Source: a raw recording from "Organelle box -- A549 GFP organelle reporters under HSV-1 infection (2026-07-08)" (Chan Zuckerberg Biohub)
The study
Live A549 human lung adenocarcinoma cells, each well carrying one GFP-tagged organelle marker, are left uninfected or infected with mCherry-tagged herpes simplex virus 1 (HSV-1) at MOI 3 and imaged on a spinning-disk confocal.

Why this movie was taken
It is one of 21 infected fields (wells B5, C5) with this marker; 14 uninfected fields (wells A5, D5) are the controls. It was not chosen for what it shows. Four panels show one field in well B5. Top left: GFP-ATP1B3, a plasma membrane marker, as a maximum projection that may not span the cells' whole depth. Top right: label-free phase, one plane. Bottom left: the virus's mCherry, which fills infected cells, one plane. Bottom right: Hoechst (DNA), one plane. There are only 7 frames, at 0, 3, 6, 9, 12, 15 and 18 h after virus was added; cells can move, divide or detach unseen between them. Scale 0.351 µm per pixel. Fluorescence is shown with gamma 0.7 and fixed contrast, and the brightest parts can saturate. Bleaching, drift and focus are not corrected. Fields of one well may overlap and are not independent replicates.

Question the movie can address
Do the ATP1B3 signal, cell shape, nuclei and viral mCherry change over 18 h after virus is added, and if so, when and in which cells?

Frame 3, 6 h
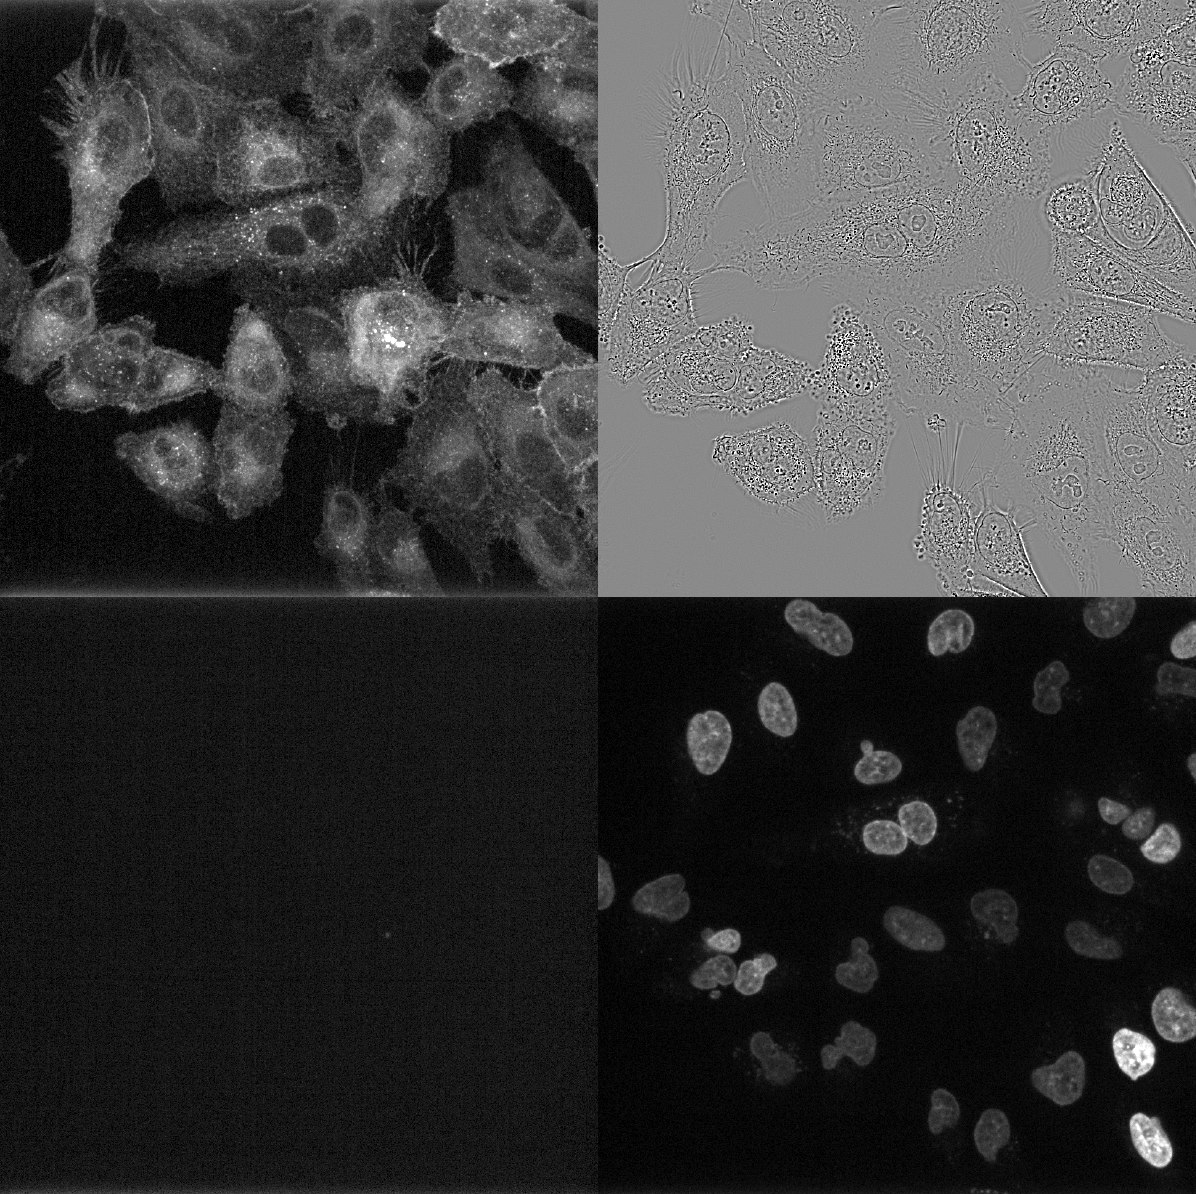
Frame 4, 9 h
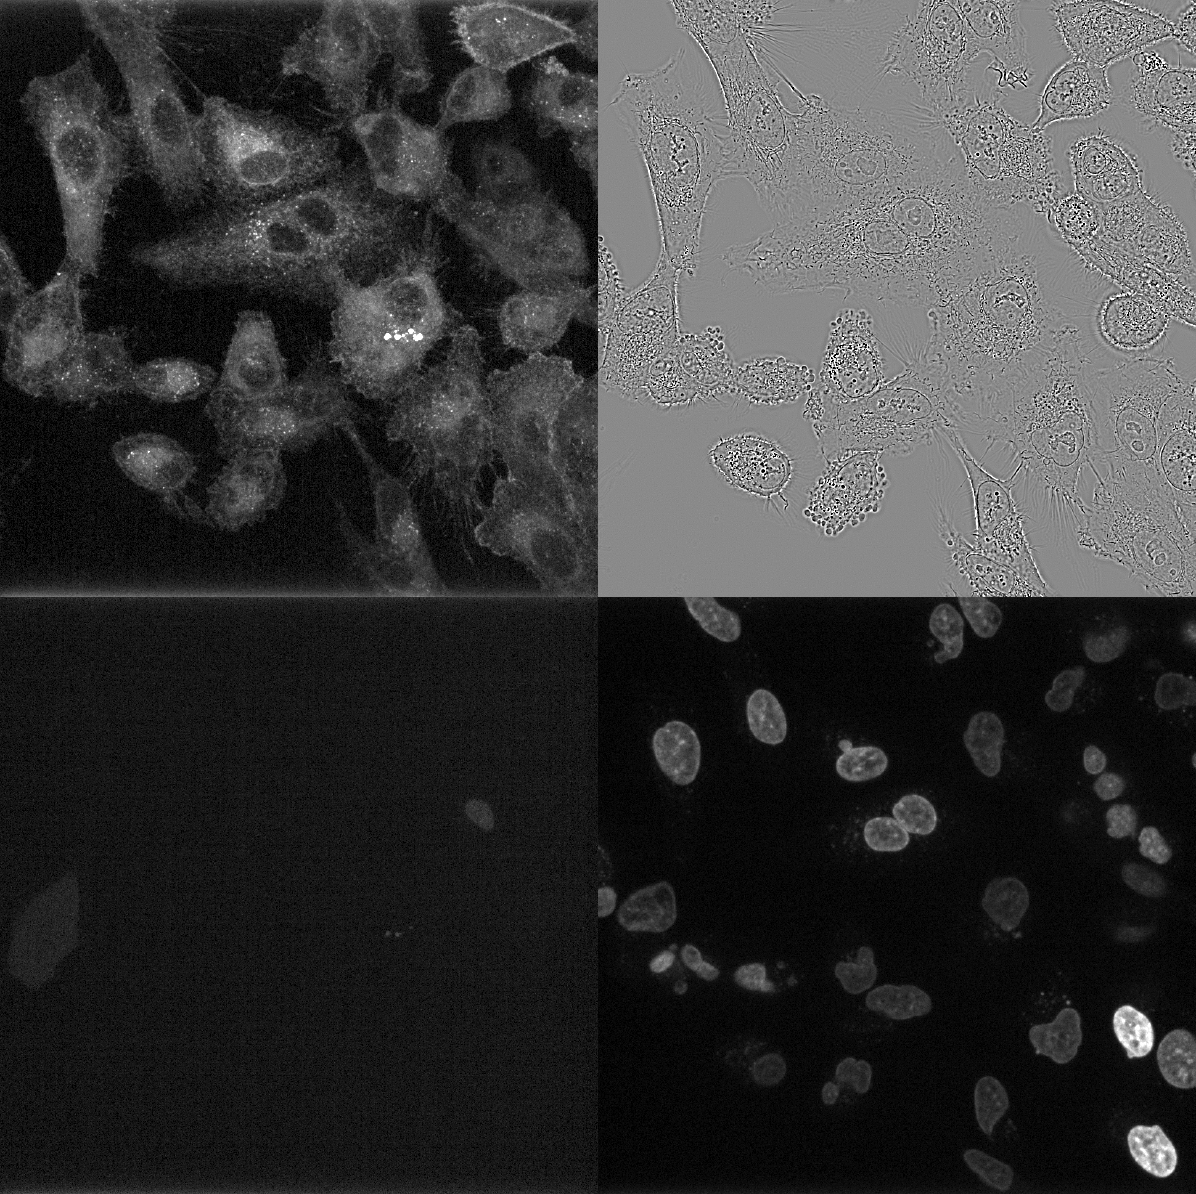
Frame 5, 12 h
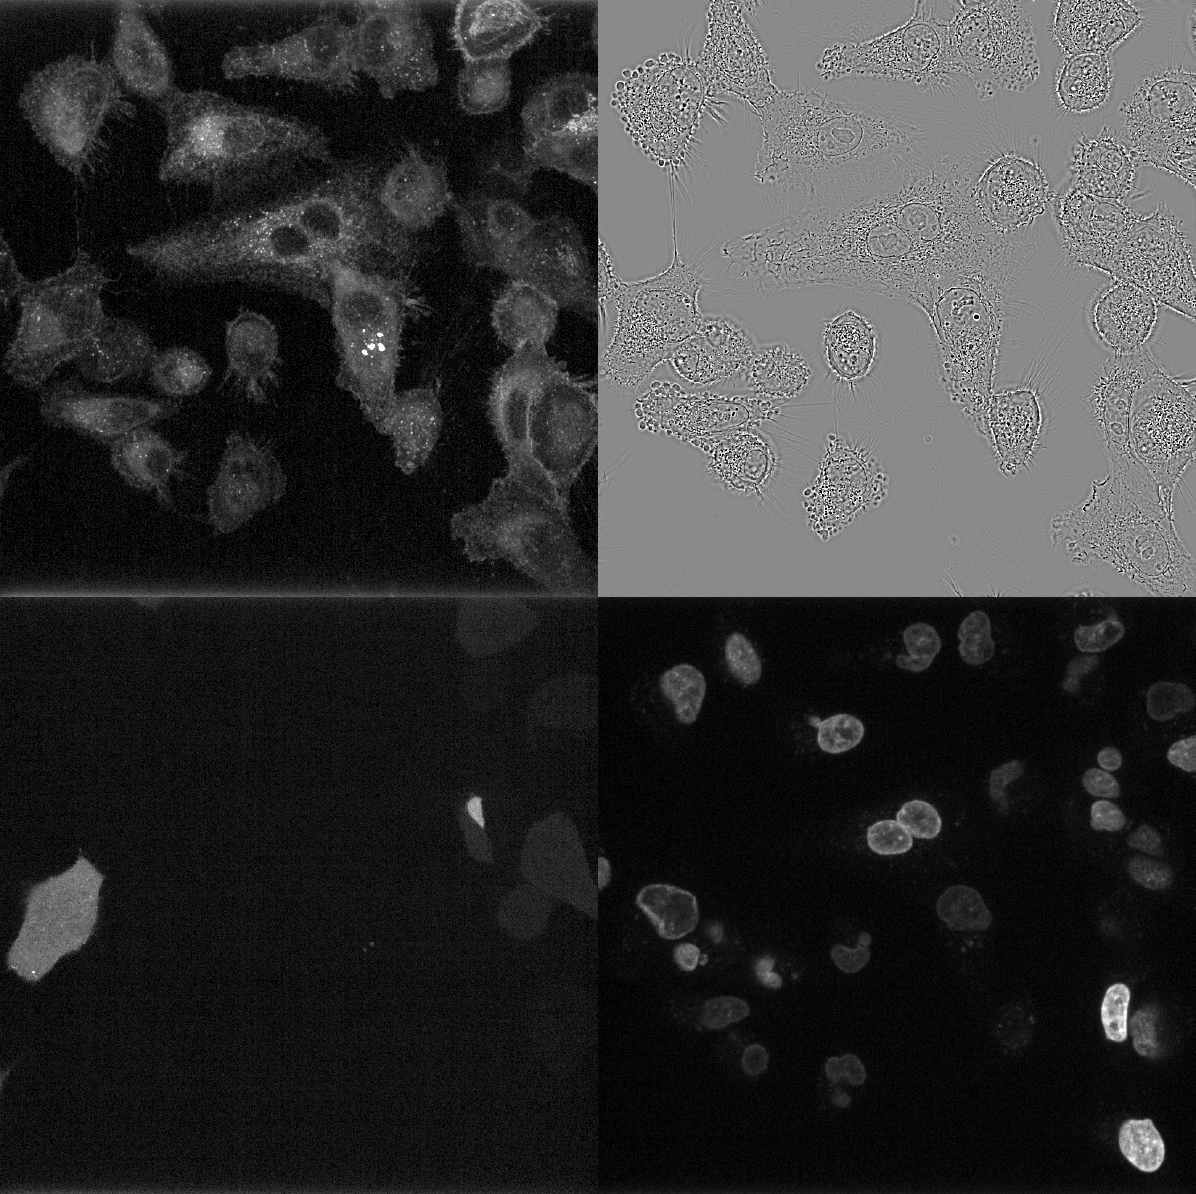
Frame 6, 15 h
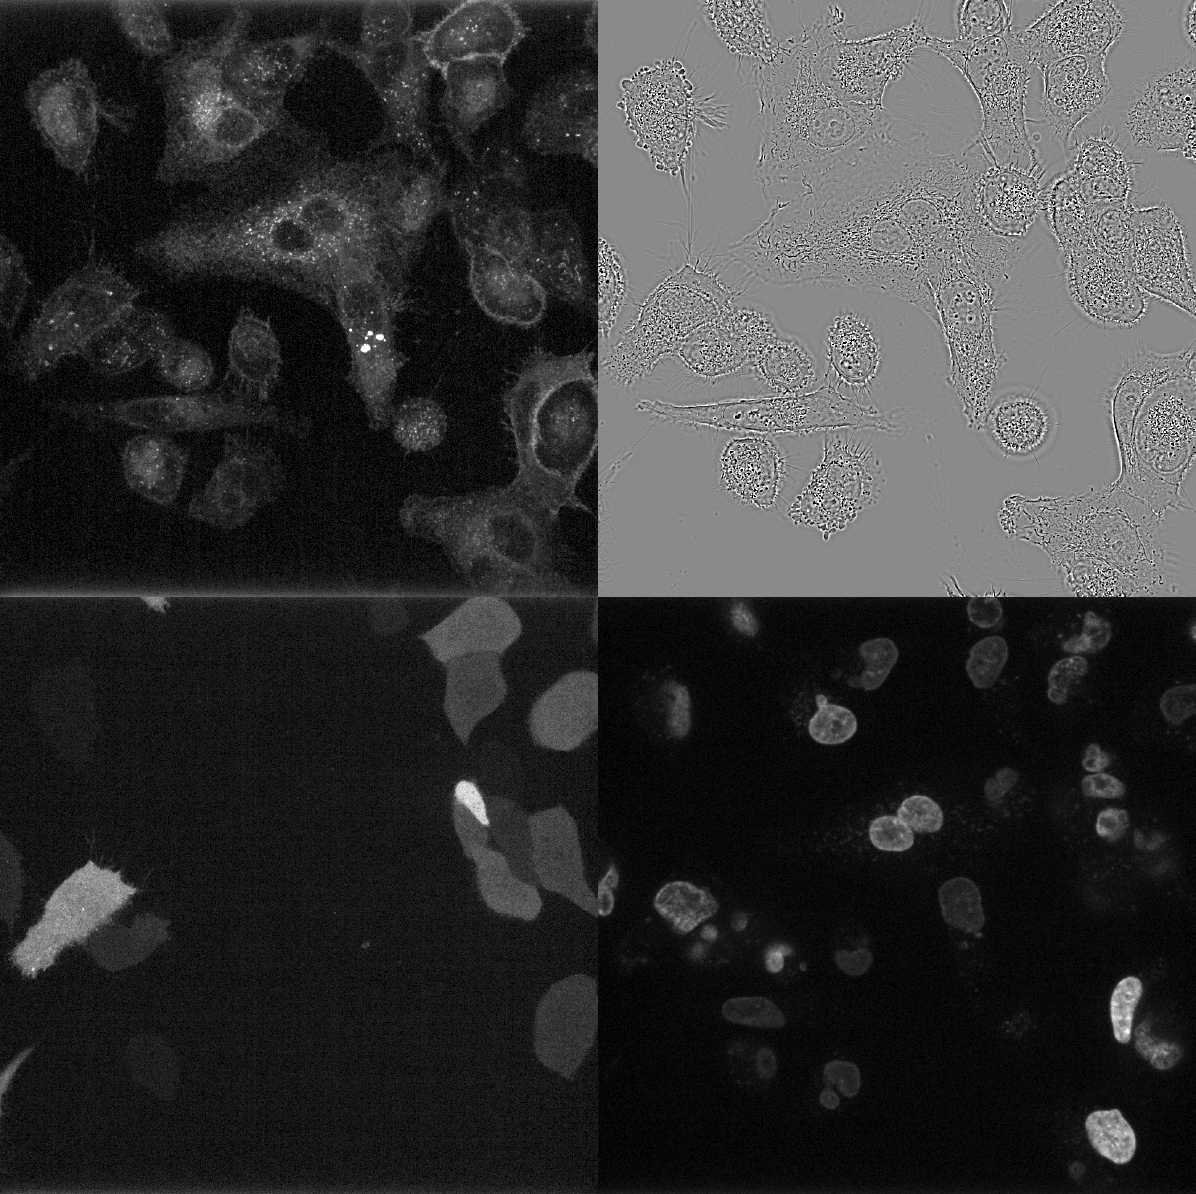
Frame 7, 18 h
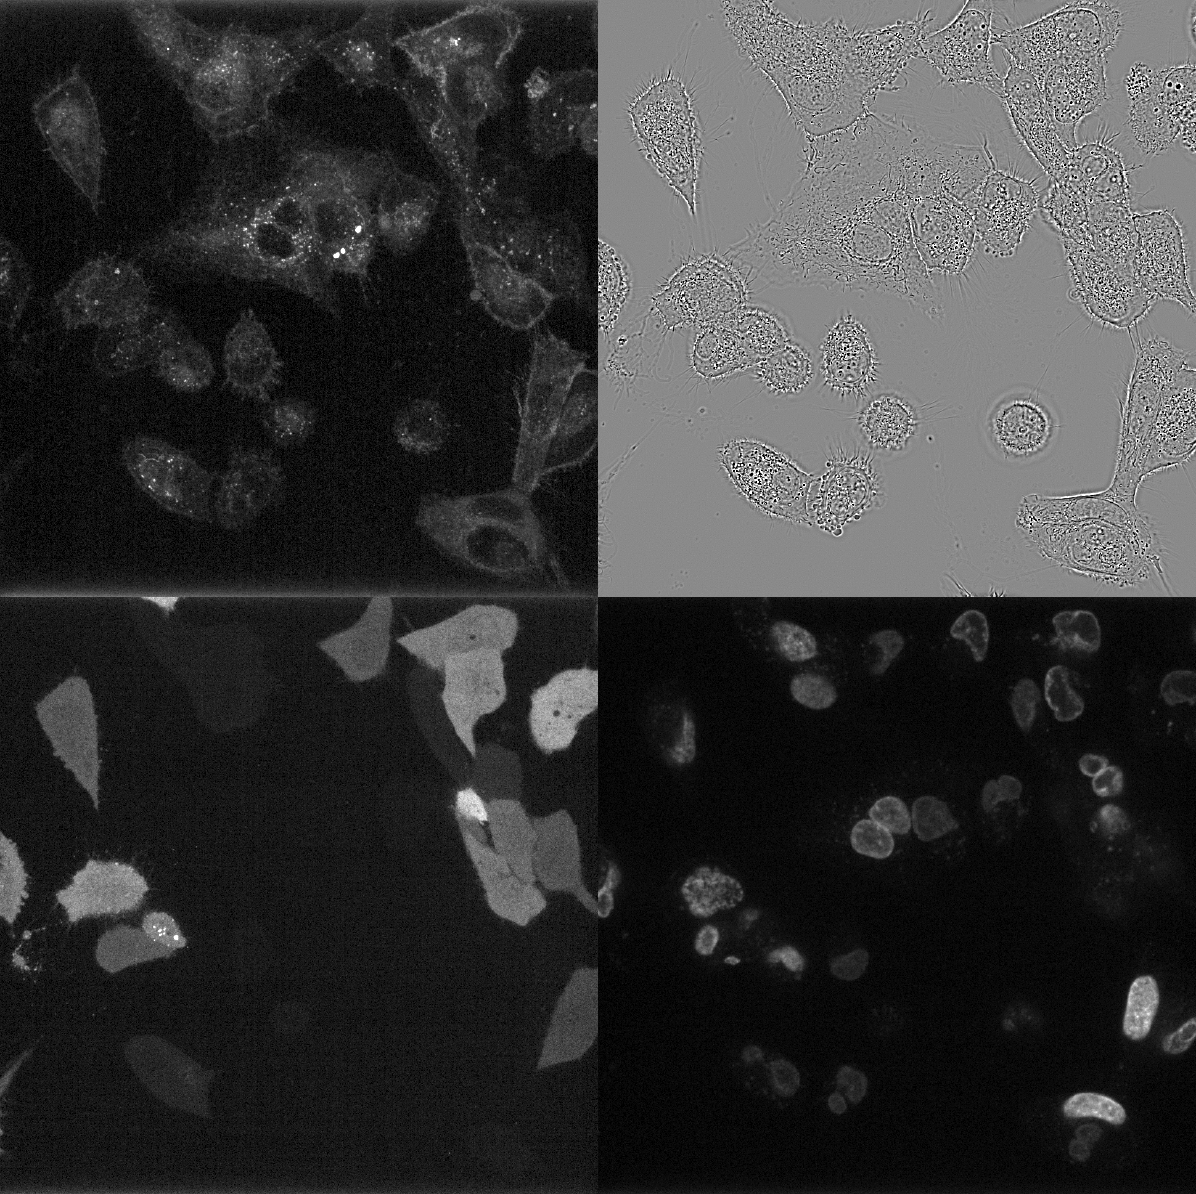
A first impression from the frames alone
ATP1B3 loss and retraction come before the viral reporter and do not depend on it within the field. Seen: ATP1B3 already dims and margins pull in by 6 h, while cell-filling mCherry first appears at 9 h in only two cells. Dark areas become as dim as positive ones, and the mean loss is about 70% by 18 h against about 20% in two uninfected fields. Inference: candidates are host shutoff by incoming virion protein in cells that never show reporter, internalisation of the pump, a secreted signal, or a property of the inoculum or well. If pump really leaves the surface, cell volume and adhesion could change, since from other work the Na/K-ATPase β subunits also take part in adhesion.

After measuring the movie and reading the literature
Surface marker usually fades before the viral glow
In herpes-infected wells, 26 of 36 tracked lung-cell nuclei that later showed the virus's red glow had lost half of a tagged surface ion-pump subunit beforehand, but 10 had not, and what causes the loss was not tested.

The tests that would name a cause cannot be run here: there is no mock inoculum, mutant virus, IE marker, surface stain or other GFP marker. What follows is timing.

The Na/K-ATPase beta3 subunit sits on the cell surface. Its GFP signal falls by 70-77% over 18 h in three infected fields from two wells, and by 19-23% in two uninfected fields. I linked nuclei from frame to frame and asked which comes first. Of 36 nuclei that lit up by 18 h, 26 had lost half their GFP at an earlier frame, 5 at the same frame, and 5 later or never. In the main field the count is only 3 of 6.

The claim of loss by 6 h is weaker than it looks. The median dark nucleus is at 0.68 of its start against 0.84 uninfected, but only 19 of 46 lie below the uninfected 10th percentile, and 2 of 14 in the main field. At 9 h it is 33 of 42. Some margins pull in by 6 h, yet cell area hardly changes until 9-12 h.

Whether loss depends on the reporter within a field is open. GFP ratio does not track onset (rho 0.16-0.21, n=46), with little power. Most dark cells later light. Nine tracked cells stay dark to 18 h, and seven of them lose half, one probably mislinked. The clear exception is a flat binucleate cell with textured chromatin that stays within the uninfected range. It argues against a uniform well or lighting effect, but it is one cell, a hand box in it falls to 0.58 at 18 h, and another dark cell with textured chromatin (20) did dim.

Projection could contribute. The maximum projection may miss part of rounded cells, and black-point clipping exaggerates low values. Neither readily explains dimming while area is unchanged at 6 h, or its absence in uninfected fields. Linking over 3 h gaps can swap cells; dropping long jumps keeps the 9 h result (21 of 26) but leaves 0 of 7 in the main field at 6 h.

I favour infection below reporter detection with host shutoff, at about 60%. This is inference: vhs removes about 30% of cellular mRNA per hour by 2-8 h. An inoculum effect, abortive infection or a bystander signal remain possible. The nearest paper I opened, PMC7539533, shows many surface proteins down by 6 h in bulk. What is left as new is only the single-cell order for this marker. The record reports none of it.

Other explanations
Probabilities are for being the main cause and, with the best explanation, add to about 100%.
1. Property of inoculum or well (medium change, debris), about 12%. For: cells dark to 18 h dim in 7 of 9, no mock inoculum. Against: a preserved cell in the same medium (one cell only).
2. Abortive infection or incoming tegument only, about 10%. For: the 7 of 9 above. Against: they are a minority; most cells light later.
3. Secreted bystander signal, about 8%. For: the same 7 and no link with onset. Against: the preserved cell; no spatial test was made.
4. Bleaching, focus, illumination or projection geometry, about 7%. Uninfected wells lose 19-23% and area is unchanged at 6 h, but Hoechst also falls more in infected wells, the projection may not span the cells, and rounding coincides with the larger losses at 9-12 h, so it may add to the late part.
5. Selective internalisation or degradation of the pump rather than shutoff, about 3% as a separate cause; not distinguishable here. Bright puncta at 12-18 h fit, but some cells have puncta at 0 h.

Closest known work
Nearest: PMC7539533 (opened in passages): bulk proteomics of HSV-1 infected HaCaT cells. At 6 h 121 plasma membrane proteins were down more than 2-fold, only 9 of them in whole lysate, so mainly sequestration. Same: surface-protein loss by 6 h. Differs: bulk, MOI 10, no reporter timing; ATP1B3 not hit in the text, tables not readable. Left as new: only the single-cell order of ATP1B3-GFP loss against a reporter, in A549.
PMC7925104 (opened in passages): vhs degrades about 30% of cellular mRNA per hour by 2-8 h. Same: an early enough cause. Differs: RNA in fibroblasts.
PMC5671993 (opened in passages): mCherry HSV-1 onset mostly 100-300 min in Vero at MOI 5. Same: asynchronous onset. Differs: earlier, no host marker.
PMC10374626 (opened in passages): HSV-1 changes infected cells and uninfected neighbours. Same: possible bystander effect. Differs: fixed cells, other markers.
PMC6249643 (abstract only): label-free HSV cytopathic effect.

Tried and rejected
A_5_1 as a control: focal plane misses the cells. First nucleus segmentation fragmented shrunken nuclei and gave NaN rings; replaced for tracking. Sub-threshold mCherry against cell-free background: does not rise by 9 h (main 2.5 then 3.0; B_5_7 1.8 then 1.9; C_5_6 1.6 then 1.5); it rises at 15-18 h in B_5_7 and 18 h in C_5_6. Track 12 and the last point of 13 are linking errors. Track 18 jumps from a bright whole nucleus to fragments between 0 and 3 h and is probably mislinked; without it, 6 of 8 dark cells lost half. Hand box in the binucleate cytoplasm: 242, 214, 240, 236, 200, 201, 141, so 0.83 of the start at 15 h but 0.58 at 18 h, when the cell and its neighbours had moved. First-draft wording that the larger part of the loss precedes mCherry was untested; now counted at 31 of 36. First-draft use of the binucleate cell as strong evidence is withdrawn: it is one cell in three fields.

